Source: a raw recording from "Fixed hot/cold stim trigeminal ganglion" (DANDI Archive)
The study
The authors image neurons in larval zebrafish by two-photon microscopy while flowing water is warmed and cooled in a fixed sequence. They target the trigeminal ganglion, which holds the head's somatosensory neurons; the study description also names the lateral hypothalamus.

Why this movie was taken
It is one of several planes per fish, each with its own run, and was not chosen for what it shows. The larva is 6 days old, nac -/-; Elavl3-H2B:GCaMP6s. This nuclear calcium indicator brightens as calcium rises with activity. The file name says 'vglut', possibly a second label. The single panel is aimed at the trigeminal ganglion but may include neighbouring brain and ganglia; nothing is labelled. 198 frames, 5.4 s averaged each, 0-1073 s; 0.434 µm pixels; fixed contrast, light smoothing, no motion or bleaching correction. Shifts sideways or in depth can mimic activity; brief events are blurred. Main temperature points (s: °C): 0: 24.4; 27: 23.7; 76: 18.2; 103: 24.9; 135: 23.8; 160: 30.5; 193: 28.5; 222: 34.1; 254: 32.4; 318: 31.9; 335: 30.0; 412: 17.7; 495: 17.6; 540: 24.9; 625: 25.4; 659: 32.5; 732: 32.3; 807: 25.3; 866: 24.1; 921: 17.8; 969: 17.6; 1004: 28.6; 1019: 28.9; 1051: 25.2; 1073: 32.7.

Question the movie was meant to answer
Does fluorescence of cells in this plane change with water temperature, and if so where and when?

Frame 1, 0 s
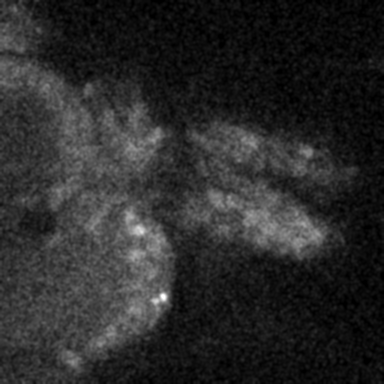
This plane catches the side of the larval head, where two elongated clusters of neuronal cell bodies lie just outside the brain. One or both probably belong to the trigeminal ganglion; the other could be a neighbouring cranial ganglion, such as an anterior lateral line ganglion, since nothing here is labelled. I will call the cluster nearer the large rounded lobe of the brain posterior and the other anterior, which assumes a head direction that the plane does not confirm. In zebrafish, trigeminal neurons send free endings into the head skin and central axons into the hindbrain. Warming or cooling gates thermosensitive channels in those endings (zebrafish TRPV1 works as a heat sensor [PMC12729289]), and the resulting spikes let calcium enter. Elavl3-H2B:GCaMP6s reports that calcium from the nucleus, so signals lag and outlast firing, and axons and neuropil stay largely dim.

The temperature sequence will test whether some cells respond to heat, others to cold, and whether they follow absolute temperature or its rate of change.

At 24.4 °C, before the first cooling, the ganglion cells carry a moderate, patchy signal with only a few slightly brighter nuclei. In the brain, cell bodies line the rounded margin around a dimmer interior, probably neuropil, and a few compact spots at that margin are the brightest. These may be active neurons, but one frame cannot separate activity from high indicator expression, so this is a reference state rather than a demonstrated resting one.

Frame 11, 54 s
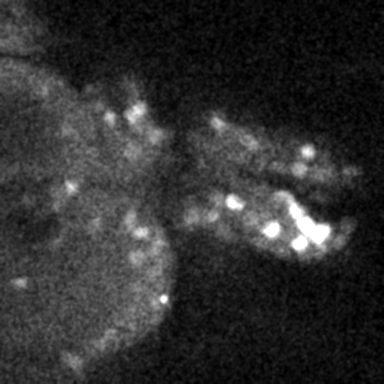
Cooling is probably recruiting a subset of sensory neurons. As the water falls from 23.7 °C toward 18.2 °C, one neuron in the anterior cluster brightens gradually from about 27 s, is close to its maximum by 44 s and holds there, and a second one, nearest the brain, is clear by 49 s. The other cluster is still unchanged at 49 s; then, at 54 s, several of its nuclei flare together, most strongly at the end farthest from the brain, while many neighbours stay dim. The gradual rise suits graded cold-gated drive, whereas the synchronous flare suits a single brief event. Teleosts such as tilapia lack TRPM8, the main mammalian cold sensor [PMC12729289], so other channels presumably transduce the cold.

Two deeper brain cells are bright by 44 s, in step with the cooling. Three at the anterolateral margin instead jump at 54 s, together with the flare, perhaps through shared sensory input or arousal. The flare could be a cold threshold being crossed, or touch-type firing during a struggle, and only repeated coolings can separate these. A depth shift alone is unlikely, since the brain outline holds. The brightest margin spot stays steady, so it is probably not temperature-driven.

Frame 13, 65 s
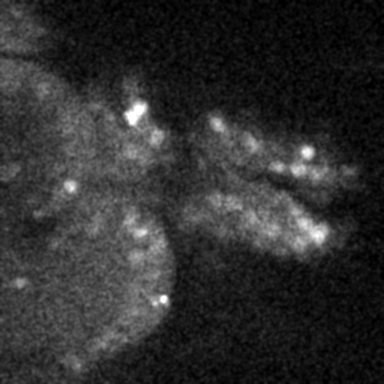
The flare in the posterior cluster was a brief burst: its nuclei lose much of their signal by 60 s and are close to their neighbours by 65 s, with only the end farthest from the brain still raised. The water is still cooling toward 18.2 °C, so these cells are not simply reporting absolute cold. They may adapt quickly or signal cooling rate, but touch-type firing during a struggle fits as well. The fall over about 10 s is plausible for slow nuclear GCaMP6s clearing after firing has stopped.

The anterior cluster behaves differently. A row of nuclei on its side facing the other cluster brightens gradually through 65 s, and its brightest neuron stays lit, as expected if cold drives more sustained firing there. A pair of cells at the brain's anterolateral margin also rises by 60 s and holds, while a neighbour fades.

The posterior cluster's nuclei look less distinct at 65 s, so a small depth shift may exaggerate its dimming, but it would not readily explain the opposite changes nearby.

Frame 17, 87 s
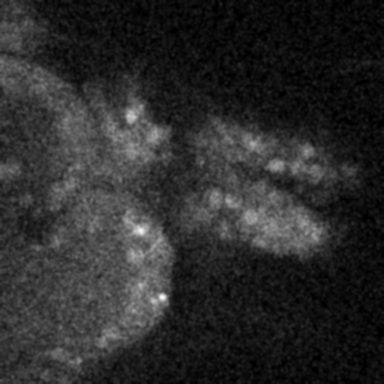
The anterior cluster's putative cold-activated neurons switch off as the water rewarms. Its brightest neuron and most of the row beneath it stay lit through the 18.2 °C minimum at 76 s, then dim at 82 s and markedly by 87 s, while the cell nearest the brain is already fading at 76 s. Warming probably closes cold-gated channels in the skin endings, so firing stops and nuclear calcium clears. Because there was no cold hold, loss of absolute cold and the end of cooling remain indistinguishable; the plateau near 17.6 °C from 412 s can separate them.

The anterolateral brain pair and a deeper brain cell fade along with them, suggesting shared sensory drive, whereas a lateral-margin neuron stays bright. The posterior cluster's far end had dimmed by 71 s, before rewarming, which supports a transient burst there.

At 87 s the steady margin spot is also dimmer and other nuclei sharpen, so a small depth shift may exaggerate the last drop, though the decline began earlier.

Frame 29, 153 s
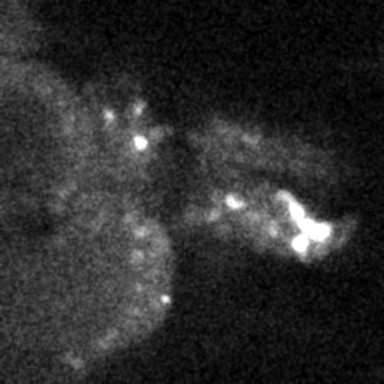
Warming now probably drives a subset of sensory neurons in the posterior cluster. Its nuclei stay near baseline through 147 s, while the water holds near 24-25 °C and then begins to warm. By 153 s, at roughly 28-29 °C, a tight group at the end farthest from the brain has saturated, along with a cell nearer the brain, while most neighbours stay dim. Such a steep rise suggests strong, nearly synchronous firing, perhaps through heat-gated channels such as TRPV1 in skin endings. But much the same group, including the proximal cell, fired in the cold flare, and two forward brain cells flash with it as they did then, so touch-type firing during a struggle remains a serious alternative. The brain is displaced by about 0.2 µm at the same moment, as movement would do, though that would hardly create this signal alone.

The anterior row was already dim by 98 s and stays dim, consistent with cold-preferring cells. In the anterolateral brain, a neuron just medial to the cell nearest the ganglia lights abruptly at 103 s, as the rewarming from 18.2 to 24.9 °C ends, and stays saturated. It may signal recovery from cold, perhaps by rebound. The cell nearest the ganglia rises only briefly around 131-136 s, as the water eases down to 23.8 °C.

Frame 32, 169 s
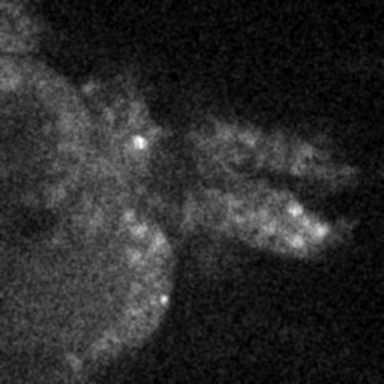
The posterior-cluster neurons have probably stopped their burst, and their nuclei are clearing calcium although the water is still near 30 °C. The cell nearer the brain and the edge of the distal group facing the anterior cluster weaken by 158 s, before the water levels off near 30.5 °C at about 160 s. The distal core stays saturated through 163 s, then drops to three modestly bright nuclei by 169 s.

Sustained coding of absolute warmth therefore fits poorly; rapid adaptation or sensitivity to warming rate fits better. But the cold flare at this end was also brief, so touch-type firing during a struggle gains weight, and my heat-channel reading is weaker. The next heating, toward 34 °C, can test this.

The two forward brain cells are near background again by 158 s, so they flashed only at the burst's onset, as a shared sensory or arousal signal would. The medial anterolateral neuron dims only slightly, so its drive does not depend on the ganglion burst. The anterior cluster is not part of the burst, though its far nucleus is slightly raised by 163-169 s.

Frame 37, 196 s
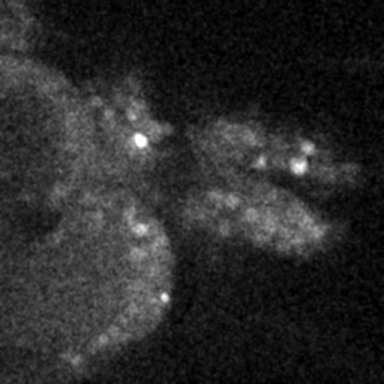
Slight cooling from a warm level is probably now recruiting neurons in the anterior cluster. Two neighbouring nuclei brighten clearly at 174 s, as the water turns down from about 30.8 °C toward 28.5 °C. The one facing the posterior cluster climbs to its peak around 185-196 s, and a third, nearer the brain, emerges by 191 s. The two brightest sit where earlier cold-activated cells did, including the first neuron to respond to cooling. If they are the same, they signal a fall from a recently adapted temperature rather than absolute cold, since 28-30 °C is warmer than the start. A delayed heat response remains possible, because the far nucleus was faintly raised by 163-169 s, just before the water turned; the coming rise toward 34 °C should silence cooling cells but not heat-driven ones.

The posterior cluster's distal nuclei reach baseline by 174 s, so their burst is over. The medial anterolateral neuron stays saturated, more than 90 s after the rewarming from cold that preceded it, so a long-lasting drive keeps it active. A small depth shift may contribute to the anterior rises, but wouldn't readily explain their staggered, sustained course.

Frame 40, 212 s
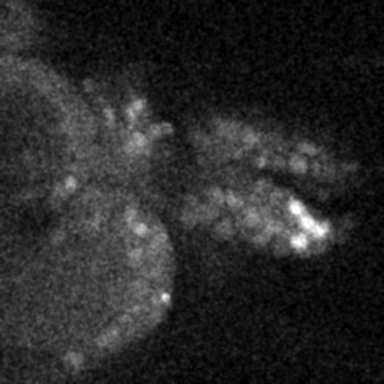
The two ganglion clusters have swapped activity as the water warms from 28.5 °C to about 33 °C, which supports separate cooling- and heating-linked neurons. The anterior cluster's three bright nuclei fade from 202 s and are near baseline by 207-212 s, as predicted if warming silences cooling cells; a delayed heat response now fits poorly. At least four nuclei at the posterior cluster's far end stay dim at 202 s, rise by 207 s and are intensely bright by 212 s.

That end has now fired in both heatings, so a link to heat gains weight over a chance event, although heat-evoked movement could still drive it. These cells were quiet near 30 °C at 202 s yet already saturated near 28-29 °C on the first ramp, so a fixed threshold is unlikely; adaptation, rate sensitivity or the timing of movements could shift it.

In the brain, the medial anterolateral neuron, saturated since the rewarming from cold, finally falls at 207-212 s as the water becomes hot, while the forward pair and a deeper cell brighten, perhaps relaying heat. Texture elsewhere in the brain is unchanged, so a depth shift does not explain these opposite changes.

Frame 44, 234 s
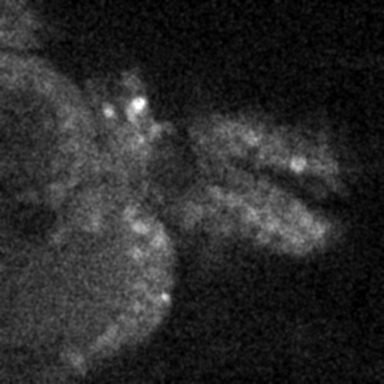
The posterior cluster's distal neurons are now firing in separate, synchronous bursts. They are bright at 212 s, at baseline at 218 s, bright again in nearly the same pattern at 223 s and indistinct by 234 s, all at 33-34 °C. The surrounding brain and the rest of the cluster keep the same texture through the gap, so the cells fell silent rather than leaving the plane. Such fast clearing of a nuclear signal implies very brief firing. Neither steady coding of temperature nor simple adaptation gives a second burst in unchanged heat; repeated heat-evoked struggling or intrinsically bursty heat-driven firing fits better.

Cooling may again be recruiting the anterior cluster, from a much hotter level. Water temperature peaks near 34.1 °C at about 222 s, and one nucleus on the side facing the posterior cluster climbs steadily from 223 to 234 s, over a drop of less than 1 °C. At over 33 °C, absolute cold cannot drive it; a falling temperature could.

Two forward brain cells also climb from 223 to 234 s, outlasting the ganglion bursts, perhaps by integrating heat input or by responding to the turn toward cooling. The deeper brain cell stays lit from 212 through 229 s, then drops.

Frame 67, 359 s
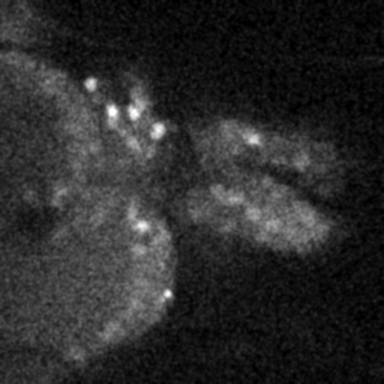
The posterior cluster's bursts recur through the hot hold and die away, and renewed cooling then recruits anterolateral brain neurons. The same distal nuclei fire at 240, 256, 272 and 289 s, about 16 s apart, while the water eases only from 33.2 to 32.1 °C. Each burst is weaker than the last, and they are negligible after about 310 s. Warming rate cannot explain this. Rhythmic firing at a hot level that slowly adapts could, and so could repeated heat-evoked struggling; the brain shifts by a fraction of a micrometre with the 240 and 256 s bursts, which favours movement.

Through the hold the forward brain cells fade unevenly, and at 316 s the neuron nearest the ganglia is the most distinct; its medial neighbour, long saturated earlier, is silent. Four cells are distinct by 338 s and bright by 359 s, including a front-edge one last lit around 98-142 s. At roughly 26 °C the water is still above its starting level, so falling temperature fits better than absolute cold. One bright cell neighbours, rather than is, the strongest heat-linked cell.

The anterior ganglion cluster is only beginning to follow: one mid-cluster nucleus, raised unevenly since about 245 s, climbs from about 349 s, while the one that lit at 234 s fades by 278 s and stays dim. This weakens my cooling-rate reading for that cell. The early brain response may draw on ganglion cells outside this plane.

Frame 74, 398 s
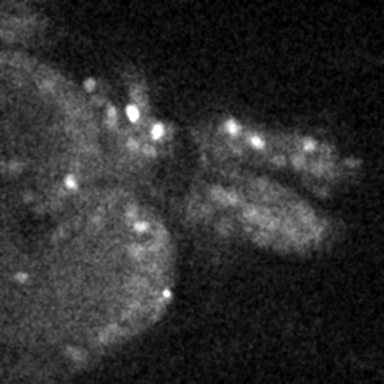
Deepening cold is now recruiting the anterior cluster, well after the brain's response began. Its one lit neuron keeps climbing and saturates. A second, toward the end farthest from the brain, rises from about 381 s, and a third, nearer the brain, lights abruptly by 398 s, near 20 °C. Cooling has been fairly steady since 335 s, so such late onsets fit staggered cold thresholds or accumulated cooling better than rate alone. Distal nuclei also look sharper, so a small depth shift may contribute.

The anterolateral brain cells diverge: the two nearest the ganglia strengthen and are saturated by about 387 s, while the two farther forward fade, one from about 376 s and the other from about 387 s. The first pair may track depth of cold and the second the early fall. Two deeper brain cells join from 392 s, as they did in the first cooling, perhaps as cold input spreads.

The posterior cluster stays quiet through the temperatures at which it flared in the first cooling, so that flare was probably not a simple cold response; struggling fits better.

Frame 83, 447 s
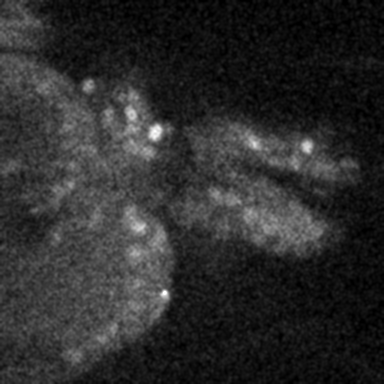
The cold hold is separating cells that adapt at different rates. With the water steady near 17.6-17.7 °C from about 412 s, the anterior-cluster neuron that lit abruptly is bright at 403 s but indistinct by 414 s, so it needs falling temperature or adapts quickly. The middle neuron lasts through 436 s and is weaker by 447 s. A few nuclei facing the posterior cluster and at the far tip peak around 409-420 s and then subside. The neuron farther from the brain is still bright at 447 s, only slightly below its peak near 414 s, so its cold-gated drive lasts longer.

The anterolateral brain pair also splits: the cell nearest the ganglia holds with modest decline, while its partner is saturated through 436 s, then dims at 441 s and markedly by 447 s. That corrects my suggestion that both track depth of cold. One deeper brain cell fades, while another fluctuates and is dimming at 447 s. Changed nuclear texture suggests a small depth shift that may exaggerate these last drops.

The posterior cluster stays quiet, further evidence against a simple cold response there.

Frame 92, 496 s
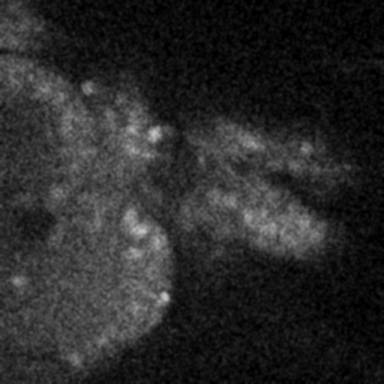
Even the slowest cold-activated neuron in the anterior cluster is now adapting. The one far from the brain has been declining steadily since early in the hold: it is still clear at 468 s, weak by 479 s and only modestly bright by 496 s, although the water holds near 17.6 °C and rewarming is only just beginning. It now looks like the slow end of a range of adaptation rates. Its skin endings' cold-gated channels may be desensitizing, or its firing accommodating. The steady margin spot is also somewhat dimmer at 496 s, so a small depth shift or bleaching may exaggerate the loss, but a decline this gradual is more easily neuronal.

The anterolateral brain neuron nearest the ganglia declines gradually but remains distinct, so its cold drive outlasts that of the visible ganglion cells, perhaps through input from outside this plane. Its partner is indistinct by 458 s. Two deep brain cells light at different times, one around 463-468 s and another from 490 s; under constant temperature, spontaneous or movement-related activity is likelier than thermal coding. The posterior cluster stays quiet.

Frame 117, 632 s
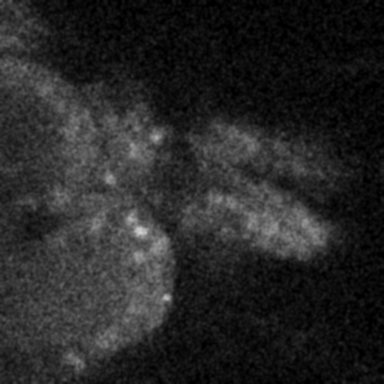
Rewarming ends the remaining cold-linked activity and again recruits the medial anterolateral brain neuron. As the water climbs from 17.6 to 24.9 °C, the anterior cluster's last lit neuron is at baseline by 512-517 s, and a front-edge brain cell fades by 523 s. The neuron nearest the ganglia dims but stays distinct through the 25 °C hold, so its signal isn't purely cold drive.

Just medial to it, the neuron that lit at the end of the first rewarming begins to rise at 534 s, is saturated from about 545 to 572 s, weakens by 588 s and is near background by 610-615 s. Both responses began as the water reached about 25 °C after cold and then outlasted the change, so it probably reports recovery from cold, perhaps by rebound as cold-driven inhibition lifts; slow nuclear calcium may lengthen it. Two brain cells flash briefly on the way: one near the front margin at 501-512 s, just as warming starts, and a deeper one at 523-528 s, during the steepest rise. Another deep cell lights by 599 s at steady temperature, so warming did not start it.

The posterior cluster shows no burst, though this ramp was nearly as fast as the second heating. Warming alone is therefore probably insufficient; its activity seems also to need absolute warmth. The heating now beginning tests that.

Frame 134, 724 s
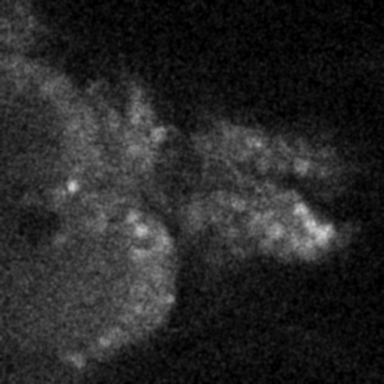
The posterior cluster's heat-linked firing has returned with the third heating, as one long burst on the ramp and then separate brief bursts during the hot hold. Its distal nuclei are quiet at 637 s and fire from 643 s, near 29-30 °C, through 659 s. They are close to baseline by 664 s, as the water levels off at 32.5 °C, then light at 692, 708 and 719-724 s with quiet intervals between, all at a constant 32.4 °C. Since rewarming to 25 °C failed to trigger them, they probably need absolute warmth, with rising temperature boosting the response. Yet repeated bursts some 16 s apart at steady heat resemble the previous hold, and suggest intermittent firing or heat-evoked struggling rather than graded coding of temperature.

In the anterior cluster, a nucleus toward the far end brightens modestly by 664-670 s and stays slightly raised at nearly steady heat. That weakens my cooling-only reading at 234 s: some cells there may respond to sustained heat or rebound when warming stops.

The medial anterolateral brain neuron brightens again, moderately, from 648 to 686 s and is silent by 697 s, while its neighbour nearest the ganglia dims during the ramp and recovers. The deep brain cell that was active in the earlier hot spell and coolings flickers at 692-697 and 724 s, loosely alongside the bursts, so it may report arousal rather than heat or cold as such.

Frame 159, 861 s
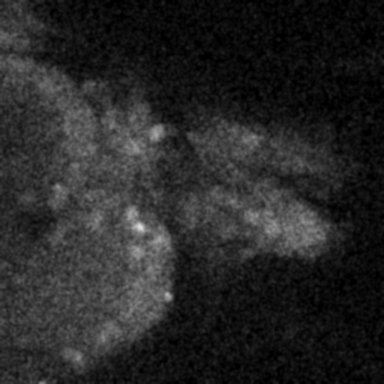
Heat-linked firing in the posterior cluster ends as the water cools, while falling temperature probably recruits the brain instead. The distal nuclei burst once more at 735 s, near 32 °C, and faintly at 757 s, near 30.6 °C, then stay quiet through 861 s, as expected if they need high temperature.

The anterolateral brain neuron nearest the ganglia does the opposite: it rises from about 741 s, soon after the water begins to fall, is strong by 768 s, near 30 °C, peaks around 784-801 s, and declines as the water levels off near 25 °C. Two forward cells rise in turn beside it, one at 757-784 s and one around 790-806 s, and a small front cell is distinct from about 795 to 839 s. This resembles the early brain response to the previous cooling from heat, well above absolute cold.

No new cell clearly lights in the anterior cluster, although the water falls through 28-30 °C, so my 196 s reading that mild cooling from warmth recruits its neurons is weakened; these cells may need deeper cold. Its far nucleus persists to 795 s, well into cooling, then fades, so sustained heat alone does not explain it, though softer focus may exaggerate the loss.

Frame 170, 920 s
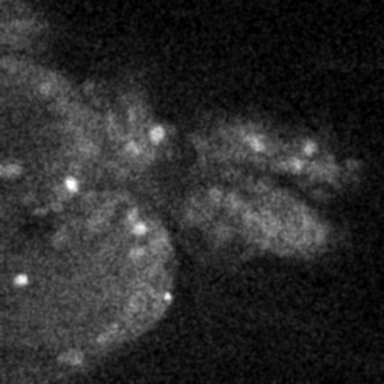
Deepening cold is again recruiting the anterior cluster. Its nuclei stay near baseline as cooling starts from about 24 °C. By 910 s, near 19 °C, one has brightened mid-cluster and another begins to rise toward the far end; by 920 s, near 18 °C, both are clear and a third has lit on the side facing the posterior cluster. Three deep coolings have now recruited this cluster, supporting cold-gated sensory drive, although onset is later than on the similar first ramp, perhaps through adaptation or different cells in focus.

The posterior cluster stays quiet on this near-repeat of the first cooling, so its early flare was almost certainly not a simple cold response.

The anterolateral brain neuron nearest the ganglia brightens modestly by 920 s. Two deeper brain cells that joined both earlier coolings respond again, intermittently: one is lit at 877-888 s and again from 904 s, the other at 888-893 s and strongly by 920 s. Tissue texture around them stays constant through the gaps, so they probably fire in separate bouts as cold deepens, perhaps with arousal or attempts to move.

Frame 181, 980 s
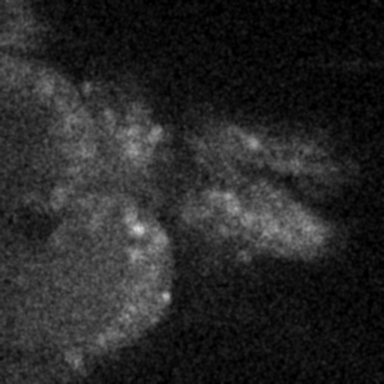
The cold-activated sensory neurons adapt while the water stays cold, and rewarming probably ends most of what remains. At about 17.7 °C the anterior cluster's nucleus facing the posterior cluster is strong until 942 s and then weakens and blurs into its neighbours; the mid-cluster cell declines slowly, while the far one stays distinct through 975 s. By 980 s, near 20 °C, the far one drops close to baseline with the one facing the posterior cluster, and only the mid-cluster cell remains modestly bright. This repeats the earlier cold hold, supporting a range of adaptation rates, perhaps from channel desensitization or firing accommodation, with warming ending the far cell's response. The steady margin spot is dimmer from 959 s, so a depth shift may contribute.

The anterolateral brain neuron nearest the ganglia fades gradually too. Of the two deeper cells, one is lost by 948 s; the other fades by 953 s but fires again around 959-970 s, so its bouts continue at constant cold. A front-edge cell lights at 937-942 s and is nearly gone by 980 s. Its onset at constant temperature argues against simple cooling-rate coding.

The posterior cluster stays quiet; slightly clearer nuclei on its brain-facing side may only reflect focus.

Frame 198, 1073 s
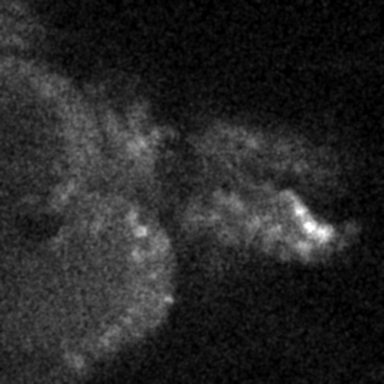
The posterior cluster's heat-linked neurons fire again only when the water becomes hot enough. They stay quiet as it warms rapidly from 17.6 to 28.9 °C, even at 1013 and 1024 s, and are still quiet at 1068 s, but a chain of distal nuclei is intensely bright by 1073 s, when a similarly steep rise reaches 32.7 °C. Matched rates with opposite outcomes strengthen the need for absolute warmth, as heat-gated channels would impose. Because these cells fired near 28-29 °C on the first ramp, recent cold may raise their effective threshold. The brain shifts by about 0.25 µm as they fire, so a heat-evoked struggle remains possible.

The anterior cluster's mid-cluster cell is at baseline by 991 s, as expected when warming removes cold drive; a far nucleus flickers at 1013 s, perhaps with focus. A deep brain cell flashes at 986-1002 s, during the steep rise from cold. It is the one that flashed on the previous rewarming, so it may signal rapid warming out of cold.

The medial anterolateral brain neuron rises from about 1013 s, as the water approaches 28.9 °C, stays saturated from 1024 to 1057 s and is much dimmer by 1068-1073 s. It has now responded late in each of the three rewarmings from cold. That supports delayed warming or rebound drive, and because it started before the water fell from 28.9 to 25.2 °C, that cooling did not trigger it.

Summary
Sensory neurons in the head ganglia convert skin temperature into spikes, and their calcium accumulates in the nucleus, where GCaMP6s reports it with a lag. Two populations emerged. In the posterior cluster, neurons at the end farthest from the brain fired in synchronous bursts whenever the water was hot: at 153-169 s, at 207-212 and 223 s, then every 16 s or so to 289 s, at 643-659 s, at intervals to 757 s, and at 1073 s. They stayed quiet on rewarming to 25 °C (to 540 s) and on the rapid rise to 28.9 °C (1013-1024 s), so warmth is probably needed. Their bursts do not grade with temperature, so the cause could be heat-driven firing or heat-evoked struggling. In the anterior cluster, a few neurons lit in each deep cooling (27-82, 349-496 and 904-980 s) and dimmed at different rates during the two cold holds, so they probably adapt. Anterolateral brain neurons followed other features. Several lit as water cooled from heat (338-359 and 741-806 s), before cold was deep, and one fired late in each of three rewarmings from cold. They may receive thermal input from ganglion cells outside this plane, although no connection is visible.

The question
Partly. Fluorescence does change with temperature in a subset of cells. The heat-linked response of the posterior distal group is clearest: bright at 153, 212, 648 and 1073 s, at baseline at 0 and 359 s. Cold responses in the anterior cluster recur (65, 398 and 920 s) but involve varying cells. Brain cooling responses show best at 359 s and the rewarming response at 109, 545 and 1029 s. Exceptions matter: the posterior cluster flared during the first cooling (54 s) but not later ones, nor in two nearby planes of this fish, and anterior cells lit near 29-31 °C at 174-196 s. In another larva a similarly placed group also burst near 24 °C, so heat is not the only trigger. Some bursts coincide with sub-micrometre brain shifts, which points to movement. Slow drift, possible bleaching and unlabelled ganglia leave cell identities, exact thresholds and rate-versus-level coding unresolved.

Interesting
1. The posterior neurons burst at 223, 240, 256, 272 and 289 s, and again at 692, 708 and 719-724 s, in nearly constant heat. This could be rhythmic firing of heat receptors, or repeated escape attempts that stimulate touch or lateral line neurons. The bursts are certain, their cause is not, and 5.4 s averaging blurs their timing; image faster with tail tracking, then repeat under paralysis.

2. Heat-linked cells sit together at the far end of the posterior cluster (153, 648 and 1073 s), apart from the cold-responsive anterior cells. This could reflect a thermal map or two different ganglia. The grouping is fairly certain, its meaning is not; image whole ganglia with trigeminal, lateral line and TRPV1 reporters.

3. A neuron just medial to the brain cell nearest the ganglia lit late in every rewarming from cold (103, 534 and 1013 s) and stayed lit for 40-100 s. It may signal recovery from cold through rebound from inhibition. Moderate confidence for the response, seen at one position in three trials and in a similarly placed cell in two nearby planes of the same fish; low for the mechanism. Vary the cold duration and block inhibition, or ablate ganglion neurons.

